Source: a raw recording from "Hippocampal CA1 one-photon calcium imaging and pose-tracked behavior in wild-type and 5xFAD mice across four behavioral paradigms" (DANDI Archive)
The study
The authors imaged dorsal hippocampal CA1 in freely moving mice in open fields and a contextual fear task, across days, genotypes and saline or MK-801 treatment, so that coding of place, movement, objects and context can be studied.

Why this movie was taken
One of many recordings, not chosen for its content. Wild-type female F31, 11 months old, is on her first 5-min exposure to a fear-conditioning chamber, a week before any shock or injection in this task. GCaMP6s (AAV, CAG promoter) brightens as calcium rises; a head-mounted miniscope images through a GRIN lens. Left: fluorescence, fixed contrast. Right: local dF/F above each pixel's 30th percentile in this clip, diffuse background (50 px median) removed, black 0 to white +17.5%; field-wide changes show only on the left. The 59.43 s clip starts 108 s into the session; 178 frames, each averaging 10 raw frames, about 0.34 s apart, so fast events are blurred. Pixels 2.5 µm; rigid motion correction (largest shift 3.6 px); bleaching uncorrected. The mouse is not shown. Scored freezing: 42.9-43.9 s. Body motion index (2 s means, arbitrary units) ranges from 40 to 486, lowest at 50-52 s and highest at 58-59.4 s.

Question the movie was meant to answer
Which places in the field change in calcium signal, when, and does this relate to movement or freezing?

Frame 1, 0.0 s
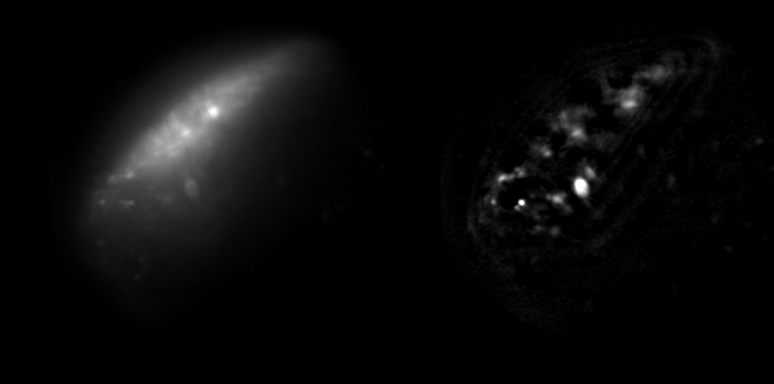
The system is dorsal CA1 of a healthy 11-month-old mouse exploring an unfamiliar chamber. Its pyramidal neurons combine entorhinal and CA3 input, and many fire as place cells; local interneurons and septal input shape when they fire. Spikes open voltage-gated calcium channels, and GCaMP6s reports the calcium that enters, rising over tens to hundreds of milliseconds and fading over a second or more. The CAG promoter is not neuron-specific, so glia or interneurons may contribute. No shock has been given, so this clip probes baseline activity during exploration and brief immobility, not fear memory.

Labelled tissue forms a bright oblique band, probably densely packed somata blurred together with neuropil and out-of-focus light, with sparser labelled cells along its lower flank. Activity is already patchy. One oval, probably a cell, is dim in raw fluorescence yet strongly above its own baseline, so its calcium is probably high now. The band's brightest spot shows no comparable rise, suggesting strong expression or resting fluorescence rather than current firing. Several patches within the band are moderately raised, probably mixing cells and neuropil. The tiny intense point at the band's lower end could be a soma or residual motion at a bright edge; its time course should help decide.

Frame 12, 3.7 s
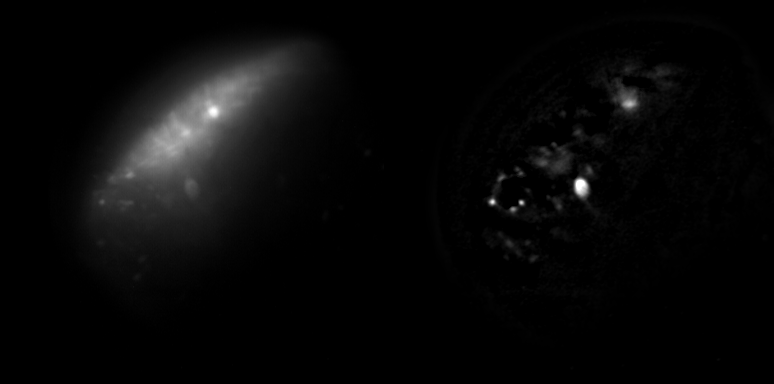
Calcium is falling across much of the band while a few sites hold it, so activity here is local and changing rather than synchronous. The mid-band patches and the one beside the oval fade over about 2-3 s, consistent with GCaMP6s decay after earlier firing, and raw band fluorescence sinks by several percent as they do. A broad, soft patch in the lower-middle band builds from about 1.3 s and persists; its blurred outline suggests neuropil or several out-of-focus cells. The upper-band focus stays raised.

The oval stays strongly elevated throughout, longer than expected from one brief burst. It is probably a cell firing repeatedly or handling calcium slowly; it is near the display ceiling, so partial decay could be hidden.

The tiny point at the band's lower end keeps its position and dims steadily from about 1 s, losing a third of its rise by 3.7 s, while another small spot nearby brightens at 3.0-3.4 s. Two cells with separate timing fit best: the smooth fall looks like slow calcium clearance, and the tissue moves less than 1 µm within the plane. Without a change in behaviour scored here, place coding cannot be inferred.

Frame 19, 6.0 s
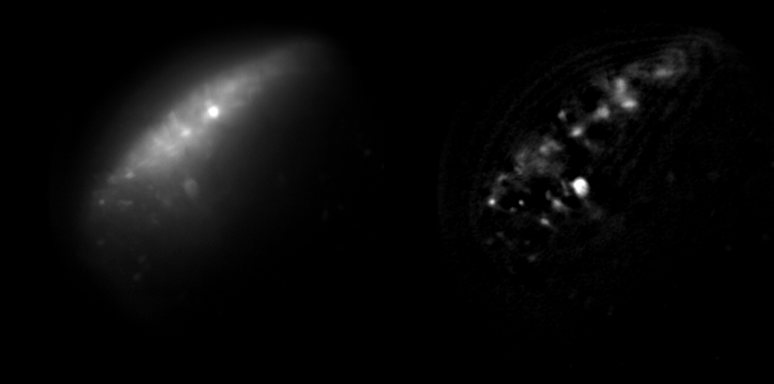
Calcium rises in stages at separate sites along the band, rather than as a travelling wave. A small mid-band focus emerges by about 4.7 s. By 5.4 s the far upper end and a second spot beside the persistent upper focus have brightened, probably as different cells or local neuropil become active. The lower-middle patch broadens but stays soft-edged, as expected of mixed, out-of-focus sources.

The last step, at 6.0 s, is abrupt: two compact sites rise together within one averaged frame. They match the band's brightest raw spot and a smaller raw spot nearby, the same smaller spot that was raised at 0.0 s, so the brightest spot is not merely static, as first suggested. Both also brighten in raw fluorescence. The band stays within about 0.3 µm in the plane at this step, too little to create such jumps, so near-coincident firing is the likelier cause. The whole band brightens by about 4% in the same frame and arcs appear toward the lens edge, so a focus change or diffuse calcium rise may add a little.

The oval remains strongly elevated, and a faint tail leaving it on the side away from the band, clearest before 5 s, may be a dendrite.

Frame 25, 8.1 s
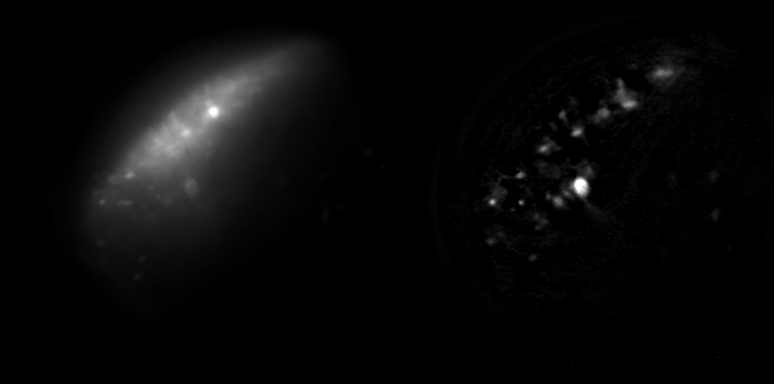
Calcium is now falling in the diffuse signal faster than in the compact sites. The soft lower-middle patch fades from about 6.4 to 7.4 s, leaving a discrete focus at its upper edge. This fits mixed neuropil or out-of-focus input subsiding around a cell that is still active, though background subtraction may sharpen the contrast.

The two sites that rose together at 6.0 s outlast that step and decline gradually, the brightest raw spot more than its neighbour. By 8.1 s the arcs are largely gone while both sites remain raised, so GCaMP6s decay after near-coincident firing now looks more likely than movement alone.

Some local rises are new: a soft patch beside the oval builds from about 6.7 s, and a small focus on the band's lower edge sharpens by 7.7 s. Faint distant spots beyond the band brighten together near 6.4 s, too weakly to exclude a focus change. The oval stays near ceiling, and its tail reappears from about 7.1 s in the same place, strengthening the dendrite reading.

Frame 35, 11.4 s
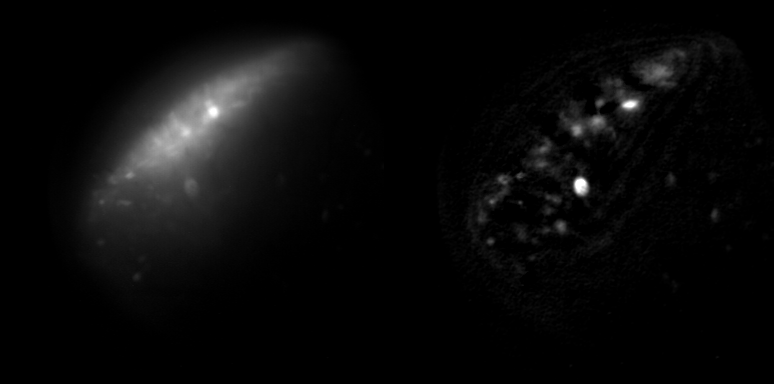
Activity is moving to new sites, with the strongest late rise in the persistent upper-band focus. It builds from about 9.7 s, then sharpens abruptly between 10.7 and 11.4 s into a compact source, probably a cell firing a fresh burst over its local neuropil. The brightest raw spot has meanwhile lost its rise by about 9.1 s, roughly 3 s after its onset, consistent with GCaMP6s decay. Its smaller neighbour brightens slightly at 8.7-9.1 s, perhaps through renewed firing there or in a cell touching it. Well below the band, a small isolated cell steps up in raw fluorescence at 8.4-8.7 s, though its rise barely shows above its own baseline yet.

The whole band brightens by about 10% from 8.4 to 10.4 s, during and just after a 2 s bin of high body motion. Diffuse neuropil calcium linked to movement could do this, and so could a focus change. Arcs and distant spots strengthen alongside. Two small patches now flank the brightest spot across a dark gap. In-plane displacement is too small to make them, so they may be neighbouring cells, but blur or focus around such a bright spot remains possible.

The oval stays near ceiling, but its tail fades after 9.1 s; falling dendritic calcium or the focus change could explain this. The patch beside it peaks near 9.7 s, then subsides.

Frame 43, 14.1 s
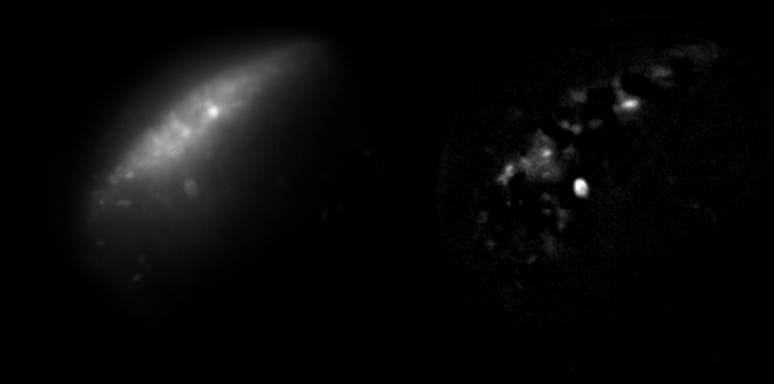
Calcium activity shifts down the band: lower-middle sites rise as the mid-band and far upper signals subside. A small elongated focus on the lower flank emerges at 12.8-13.1 s. The broad patch beside it then strengthens by 13.8 s around a compact core, which persists at 14.1 s. The core is probably an active cell within mixed neuropil and out-of-focus signal. The staggered onsets suggest separate sources, although the patch's increase overlaps a brief brightening of the whole band, by about 6% from 12.8 to 13.4 s, which may add to it. The patch outlasts that brightening, which has gone by 14.1 s.

The upper-band focus stays intense through these swings, which favours a real calcium rise. It weakens only modestly by 14.1 s, suggesting continued firing or slow decay. The growing dark gaps beside it probably reflect background subtraction and should not be read as inhibition.

The oval remains strongly elevated, but it has dimmed by about a tenth since 11.4 s, including in raw fluorescence, marking the start of a decline.

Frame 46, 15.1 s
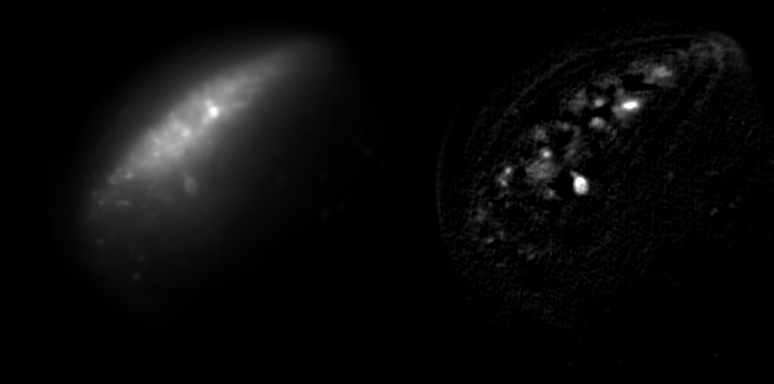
The whole labelled band brightens here more than any single cell. Raw band fluorescence climbs about 10% between 14.4 and 15.1 s, with stronger arcs and grain across the field. Diffuse neuropil calcium or a focus change could do this; the band moves less than about 0.3 µm within the plane, so sideways displacement is unlikely. Two compact rises reappear either side of the band's brightest raw spot, in the places where patches appeared at 11.4 s. They may be cells, but because they come and go with the field's brightness I would not count new firing. The upper-band focus dims at 14.4 s and re-brightens in the same way; renewed firing is possible but not separable.

The lower-middle patch weakens while its core stays bright and becomes a discrete round source, supporting an active cell within fading neuropil.

The oval remains strongly elevated but its interior is now uneven, perhaps from falling calcium or a nucleus with little GCaMP6s. A short process now shows on its band-facing side, opposite the earlier tail, and matches a faint stalk in raw fluorescence. Both are probably dendrites of the same cell; the earlier tail is no longer visible.

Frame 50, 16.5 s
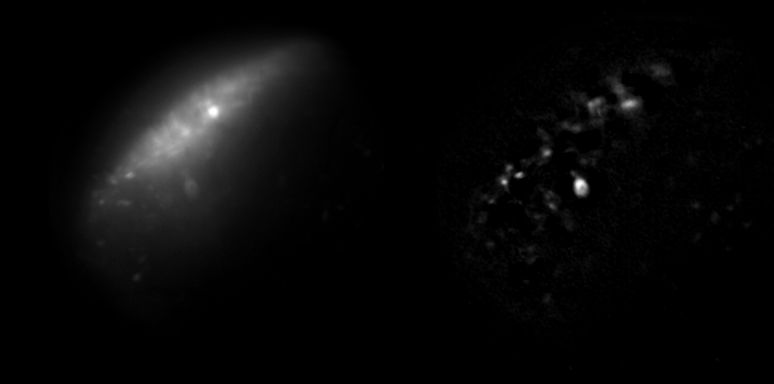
Diffuse calcium signal subsides across the lower-middle band while a few compact sources persist. The broad patch there is nearly gone by 16.1 s, about 2 s after it strengthened, whereas its round core dims only modestly. That fits an active cell outlasting neuropil and out-of-focus input. The upper-band focus also weakens gradually, probably GCaMP6s decay after its burst, and a softer patch farther up the band fades with it.

One averaged frame, at 15.4 s, is blurred throughout, as a brief head movement would cause, and sharpness then recovers. The two rises flanking the brightest raw spot turn into an irregular partial ring across this blur, so their changing shape says little about firing. A small spot at the band's lower end appears at 16.1 s and strengthens to 16.5 s. It sits on a raw spot that brightens above its level before the blur, so firing is likelier than restored focus.

The oval is still strongly raised but keeps declining, by about a tenth since 14.1 s. Its band-facing process persists as the arcs fade, so it does not depend on them.

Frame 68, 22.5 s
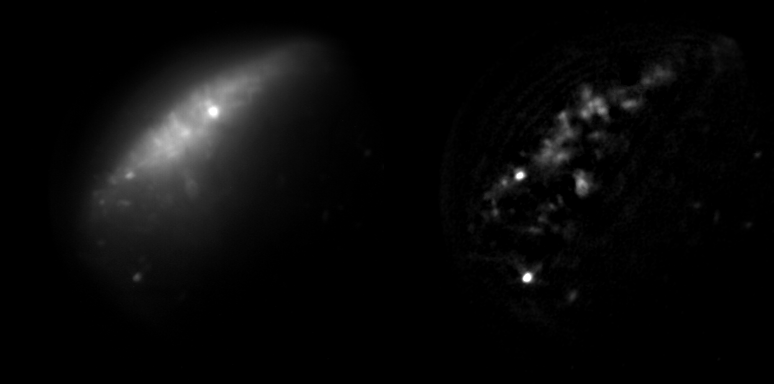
Activity is passing from a long-active cell to other sites, ending in a broad calcium rise along the band. The oval weakens steadily to less than half of its peak rise by 22.5 s, and is dimmer in raw fluorescence. This slow fall suits tapering firing or slow calcium clearance after prolonged activity.

Two cells far from the band switch on. The isolated point below it rises to 19.1 s, decays for about 2 s, then steps up again at 21.8 s, visibly in raw fluorescence, so it fires at least twice. Near the field's edge, a compact cell and its long curved process light up together at 18.1-18.5 s. A soma brightening with its process, and then fading over about 3 s, is hard to explain by focus alone.

The whole band brightens in raw fluorescence by about 10% from 21.2 to 22.5 s, as body motion begins to climb. Weak, shifting mid-band patches become extensive, suggesting recruited neuropil and several blurred cells. The lower-band source that appeared at 16.1 s has nearly faded by 21.2 s and then jumps, fitting a new burst. Movement or focus may add to the broad rise, but not to these compact jumps. No freezing is scored here.

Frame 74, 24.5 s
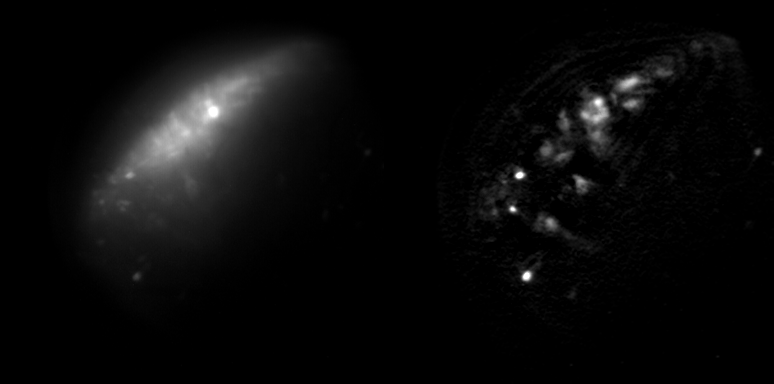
Activity is becoming patchier as the broad rise resolves into local sources, although the band as a whole stays bright in raw fluorescence through this active stretch. The diffuse mid-band signal fades over about 2 s, leaving two small foci, as expected if blurred neuropil subsides around cells that stay active. An elongated upper-band source emerges by 23.8 s and strengthens to 24.5 s, while a point below the lower-band source grows from 23.2 s. Their gradual, staggered onsets suggest separate cells or local clusters becoming active. A soft patch below the oval also builds late, with a faint extension that could be a process.

The compact lower-band source and the isolated point below the band stay near ceiling, so the 22.5 s burst now looks like real firing. Two more sources build beside the brightest raw spot, one by 22.8-23.2 s and the other by 23.8-24.2 s, giving a lumpy ring with one bright knob. The tissue stays within about 0.3 µm and other fine structures keep their sharpness, so these are probably neighbouring active cells rather than displacement. The edge cell rises a second time at 23.2-23.8 s.

The oval keeps dimming and narrows to a wedge, consistent with continued calcium clearance, although focus could alter its outline.

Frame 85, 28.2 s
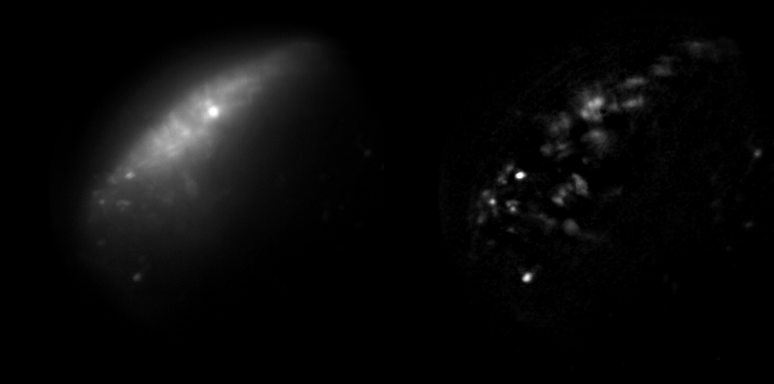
Calcium activity declines in the upper band while new foci emerge beside the oval and at the band's lower end. The elongated upper-band source loses over a third of its rise between 25.2 and 25.5 s, then fades slowly. The sources around the brightest raw spot and the upper focus drop in the same averaged frame, faster than GCaMP6s usually decays, and that frame is slightly blurred. A small focus or tilt change therefore probably adds to falling calcium, because in-plane position barely alters.

The point below the lower-band source fades over about 3 s, as expected of GCaMP6s decay, while a neighbour toward the band's end strengthens from 25.9 s to a peak near 27.2 s, probably a separate cell. The lower-band source remains near ceiling about 6 s after the broad rise, suggesting repeated firing or slow calcium clearance rather than one short burst. The isolated point has instead lost about a third of its rise, still far slower than one GCaMP6s transient.

The oval's decline has stalled. A patch beside it builds from 26.9 s as the oval elongates again; renewed local activity is possible, but the simultaneous shape change leaves a focus shift plausible. Below them, the soft patch fades as another appears next to it, so I would not assume two cells.

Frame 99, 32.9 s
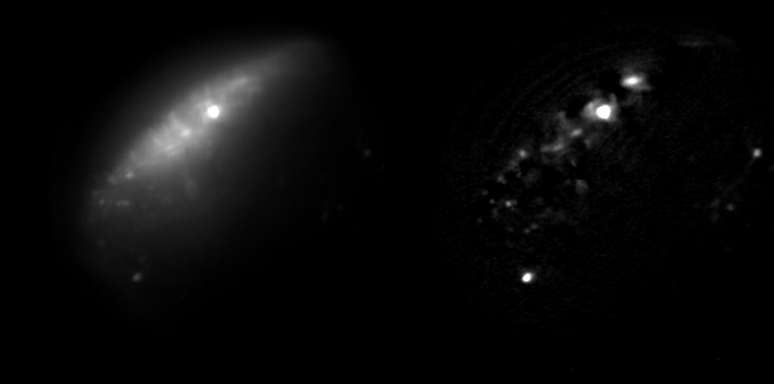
The cell at the band's brightest raw spot fires a new burst as the long-active lower-band cell falls quiet. It starts by 29.5 s and is at the display ceiling by 29.9 s, brightening in raw fluorescence too. The smaller mid-band site that rose with it at 6.0 s rises again at 29.9 s. The tissue barely moves within the plane, so this pairing is probably repeated near-coincident firing; shared input or local coupling could cause it. In other mice, novel exploration recruits synchronous CA1 ensembles within about 25 ms [PMC12517686], far below what 0.34 s averages resolve. The bright spot's rise lasts 3 s, favouring sustained firing; its dip at 32.2 s accompanies field-wide changes, so I would not count a second burst.

The lower-band source fades progressively and is nearly gone by 32.9 s, consistent with firing ending and calcium clearing. Farther up the band, the place that held the elongated source at 24 s rises sharply at 30.9-31.2 s, so the same cell or cluster probably fires again.

The oval weakens further and its neighbouring patch vanishes by 29.9 s. The isolated point decays to 31.2 s, then steps up by 31.9 s in raw fluorescence, so its long elevation is built from repeated events. The edge cell also steps up at 28.5 s.

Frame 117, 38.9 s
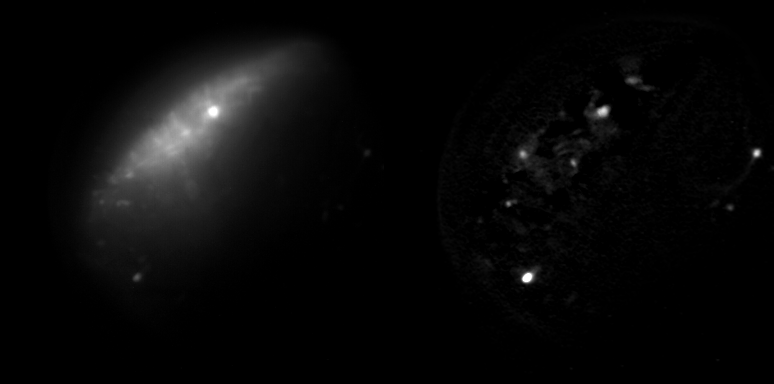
The cell at the band's brightest raw spot and the source farther up the band are losing calcium, leaving the upper band quieter. The bright spot stays compact while shrinking gradually to 37.9 s, then weakens more sharply into an irregular remnant. About 9 s of elevation suggests repeated firing that tapers, rather than one burst. The upper source also fades steadily and shows a second lobe from 35.9 s; with the tissue nearly still in the plane, a neighbouring source is likelier than displacement. The lower-band source flickers back at 33.9 s and fades again.

Soft signal around the lower mid-band focus strengthens by 34.9 s and then disperses. A separate diffuse patch below the brightest spot is clear only near 36.9 s. Both fit brief neuropil or out-of-focus activity. The lower mid-band focus outlasts its surroundings, so it is probably a cell.

The oval fades into background by 37.9 s as a small focus appears beyond its band-facing process at about 37.3 s, either another cell or part of that process. The isolated point steps up at 34.6 s; its raw fluorescence rises by about a quarter although the display is already near its ceiling. The edge cell and its process brighten from 37.3 to 38.3 s, in raw fluorescence too, so this looks like calcium rather than focus. Scored freezing has not begun.

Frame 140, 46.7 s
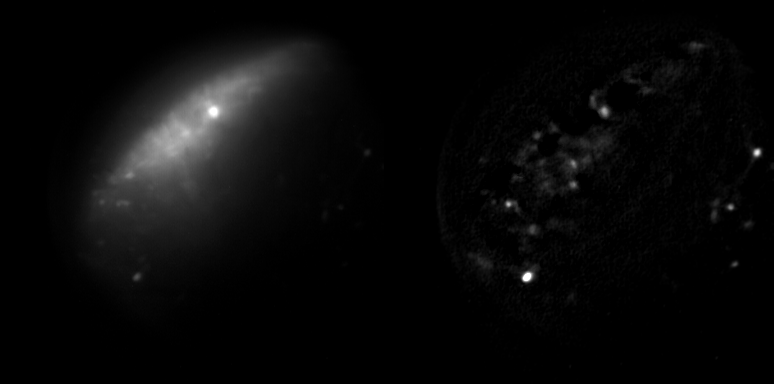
Calcium in the mid-band reaches its low just before the brief freeze and recovers within it. Soft signal around the lower mid-band focus builds at 40.3 s, breaks up by 41.6 s and is lowest at 42.6 s. A broad patch with a curved core returns from 43.3 to 44.0 s, while the mouse is still scored as freezing, and disperses by 46.7 s, probably blurred neuropil and several cells briefly recruited. The fall precedes freezing and the rise precedes its end, so this one episode does not tie the signal to immobility.

The cell at the brightest raw spot regains a compact, stronger rise at 41.6 s, then fades over about 5 s, suggesting renewed firing and decay; its earlier tapering was therefore not final.

The isolated point steps up once more at 39.3-39.6 s, its raw peak, then loses fluorescence steadily to 46.7 s. The display stays near ceiling and hides this; calcium is clearing or firing is tapering, with no visible break at the freeze.

The edge cell steps up at 43.6-44.3 s, within and just after the freeze, and clearly in raw fluorescence. It made similar steps at 28.5 and 38.3 s without freezing, so the coincidence is weak evidence. Smaller spots near it strengthen too, which could be activity or slow focus drift.

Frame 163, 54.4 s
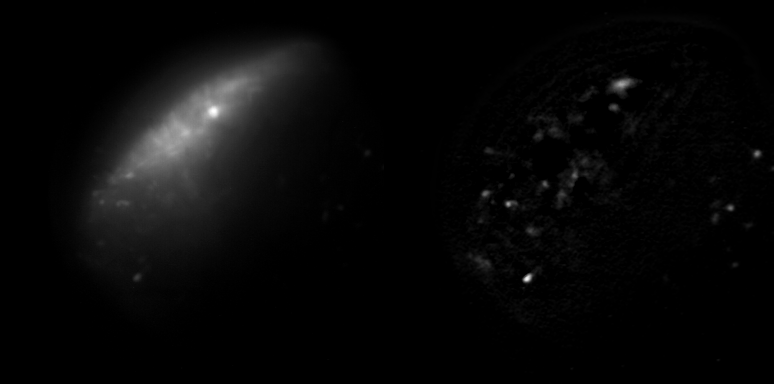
Calcium activity moves through separate upper and mid-band sources as body motion reaches its minimum, with no uniform rise or fall; raw band fluorescence changes little at 50-52 s. An elongated upper-band source emerges by 49.0 s, at the place active at 24 and 31 s, and weakens through 51.7 s. At 52.4 s one end of it brightens strongly, about 22 µm from the end that dominated before. With in-plane movement well under 1 µm, two neighbouring cells firing at different times fit better than displacement.

In the lower mid-band, a diffuse patch builds at 50.4 s and a compact focus stands out by 51.7 s, outlasting it, probably a cell within mixed neuropil. Its onset falls in the low-motion window, but activity elsewhere begins earlier, so one episode cannot establish coupling to movement. Sharp dark holes more likely come from background subtraction than from inhibition.

The rise over the brightest raw spot gives way by 50.4 s to one beside it, perhaps a neighbouring cell. The isolated point keeps losing raw fluorescence and now shrinks visibly as it leaves the display ceiling, consistent with continued calcium clearance. The edge cell peaks again at 48.0 s and then decays over several seconds, a time course more like calcium than focus drift.

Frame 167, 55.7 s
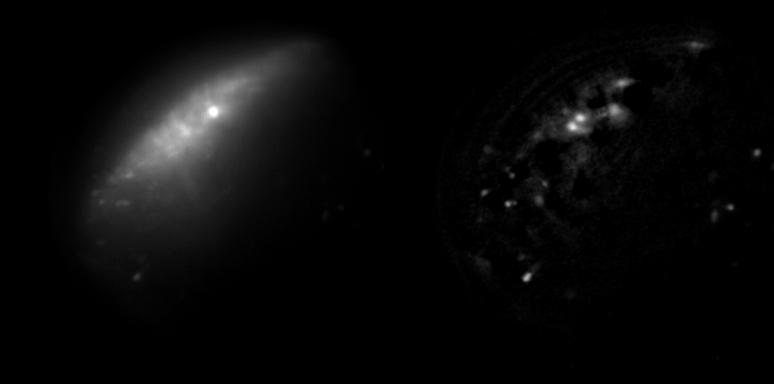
A cluster of sources in the upper mid-band becomes active together, as expected of a burst shared by neighbouring CA1 cells. Little changes until 55.1 s. By 55.4 s two adjacent foci emerge within a softer halo, and both strengthen by 55.7 s as the band also brightens in raw fluorescence, by about 10% since 54.7 s and mostly in its middle and upper parts. They are probably separate active cells surrounded by neuropil and out-of-focus signal. Neither sits on the mid-band site that rose at 6.0 and 29.9 s: the nearer one lies about 18 µm from it. The faint rise beside the brightest raw spot broadens in the same step, and a smaller focus appears on the lower flank. Common input could recruit them together, but 0.34 s averages cannot establish synchronous spiking.

The far upper end rises only slightly. The lens-edge arcs stay weak and in-plane position changes by a fraction of a micrometre, which favours calcium over movement for the pair.

The elongated upper source narrows and the lower mid-band patch fades, while the isolated point dims further, supporting calcium clearance. Behaviour cannot be assigned as the cause.

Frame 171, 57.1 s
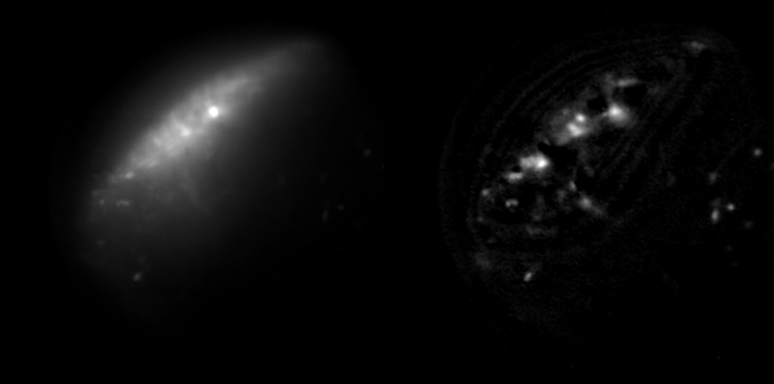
A second stretch of the band joins the activity as the upper mid-band pair holds its calcium and the mouse becomes more active. Body motion nearly triples in the 56-58 s bin, and raw band fluorescence climbs about 8% from 56.4 to 57.1 s, with stronger arcs. Diffuse neuropil calcium linked to movement could explain the broad rise, as could a focus change.

The pair stays bright through 56.4 s while the lens-edge arcs nearly vanish, which strengthens the case for real firing in two adjacent cells. Beside the lower focus, the mid-band site that rose with the brightest spot at 6.0 and 29.9 s becomes active again at 56.7-57.1 s, a third source in this cluster.

A soft lower-band patch appears at 56.7 s and jumps by 57.1 s to a bright core. Its smaller neighbour is the lower-band source of the 22.5 s burst, firing again. The source beside the brightest raw spot also intensifies. These compact jumps are too large and local for the slight in-plane movement, so cells are probably bursting as activity spreads. Below the band, a new focus and a streak appear on opposite sides of the now-faded oval, where its two processes were seen, possibly an active dendrite.

The isolated point dims again, consistent with calcium clearance.

